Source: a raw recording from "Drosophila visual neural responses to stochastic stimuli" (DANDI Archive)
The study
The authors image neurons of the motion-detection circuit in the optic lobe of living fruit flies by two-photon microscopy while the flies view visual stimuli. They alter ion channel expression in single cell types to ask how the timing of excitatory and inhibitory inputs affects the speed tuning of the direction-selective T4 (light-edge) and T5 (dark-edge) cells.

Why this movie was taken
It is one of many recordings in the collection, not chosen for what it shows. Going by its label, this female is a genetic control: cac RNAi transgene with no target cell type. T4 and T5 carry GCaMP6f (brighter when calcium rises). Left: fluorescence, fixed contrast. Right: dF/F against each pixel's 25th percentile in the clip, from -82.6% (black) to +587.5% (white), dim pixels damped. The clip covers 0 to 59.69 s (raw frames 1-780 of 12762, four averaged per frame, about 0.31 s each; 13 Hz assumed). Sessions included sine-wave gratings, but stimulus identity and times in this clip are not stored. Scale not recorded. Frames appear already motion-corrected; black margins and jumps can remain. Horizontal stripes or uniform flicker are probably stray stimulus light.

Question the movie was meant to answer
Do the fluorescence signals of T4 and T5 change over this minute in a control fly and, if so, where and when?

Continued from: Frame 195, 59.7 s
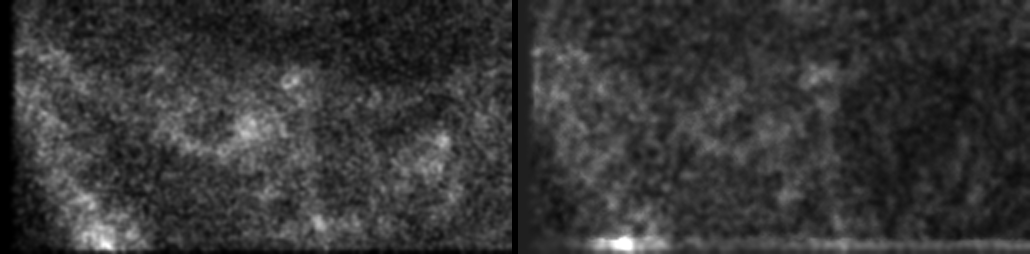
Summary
T4 and T5 dendrites compare inputs from neighbouring points in visual space. In other work, T4 answers moving light edges and T5 dark edges, and their retinotopic axons are sorted by preferred direction into four lobula plate layers (PMC5582866). GCaMP6f reports their calcium. In this control, four calcium waves crossed the labelled neuropil, each in about 1.5-2 s. Two ran from the outer-band side to the far end, at 11.4-13.2 s and 23.7-25.2 s. Two ran the opposite way along the border, at 33.2-35.1 s and 45.8-47.7 s. Waves with the same directions appear at nearly the same times in two other control flies and one fly with altered Mi1, and the other two flies examined also brighten then, so a shared moving stimulus is very likely.

Between the waves, fixed groups responded more locally: a central cluster from 8.9 s, border processes at 14.8-17.5 s and a forked border group at 58.5-59.7 s. Deep clumps often stayed bright near their own baseline, so they probably hold much indicator, but they also joined the first two waves.

A quarter of the field was lost near 12, 34-36 and 59 s, yet tissue still in view moved by only about 1-2% of the field. Failed alignment explains this better than large brain jerks. Slow drift and depth changes probably occurred near 26, 37-45, 55 and 57 s.

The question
Yes, the signals change. The main events are the four waves, which reach several hundred percent dF/F locally, with smaller, fixed-site rises near 9-12, 15-17 and 57-59 s. The frames at 33.2, 33.8 and 34.5 s show the strongest front moving along a border that keeps its line, and those at 45.8, 46.2 and 46.8 s repeat it. Signal in the dark tissue rises around the first and third waves and falls around the second and fourth. If it is stray screen light, these were light then dark edges in each direction, favouring T4 and then T5. The movie alone cannot confirm the stimulus, name the layers or fully separate T4 from T5.

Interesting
1. Direction goes with depth. The first wave ran through deep clumps, while both opposite waves hugged the border; the second wave used both strata. Oppositely tuned lobula plate layers could explain this. Confidence is moderate. Mapping direction preference pixel by pixel, with a layer marker, would test it.

2. The central border brightens at 9.8-10.5 s and again at 58.5-59.1 s, each time soon after signal in the dark tissue starts to rise. The other control with the clearest onsets steps up near 8.3, 32.5 and 57 s, about 24 s apart. These cells may answer a repeated stimulus onset or an edge passing their receptive field. Confidence is moderate, since focus also changed near 57 s. The stored stimulus record, and repeats of the same sweep, would decide.

3. The lost field always coincides with strong local activity, twice during waves and once with the border fork. Bright travelling calcium could mislead alignment, or the fly could move when the stimulus passes. Confidence in the first is low to moderate. Imaging a calcium-insensitive fluorophore and filming the legs and proboscis would separate them.

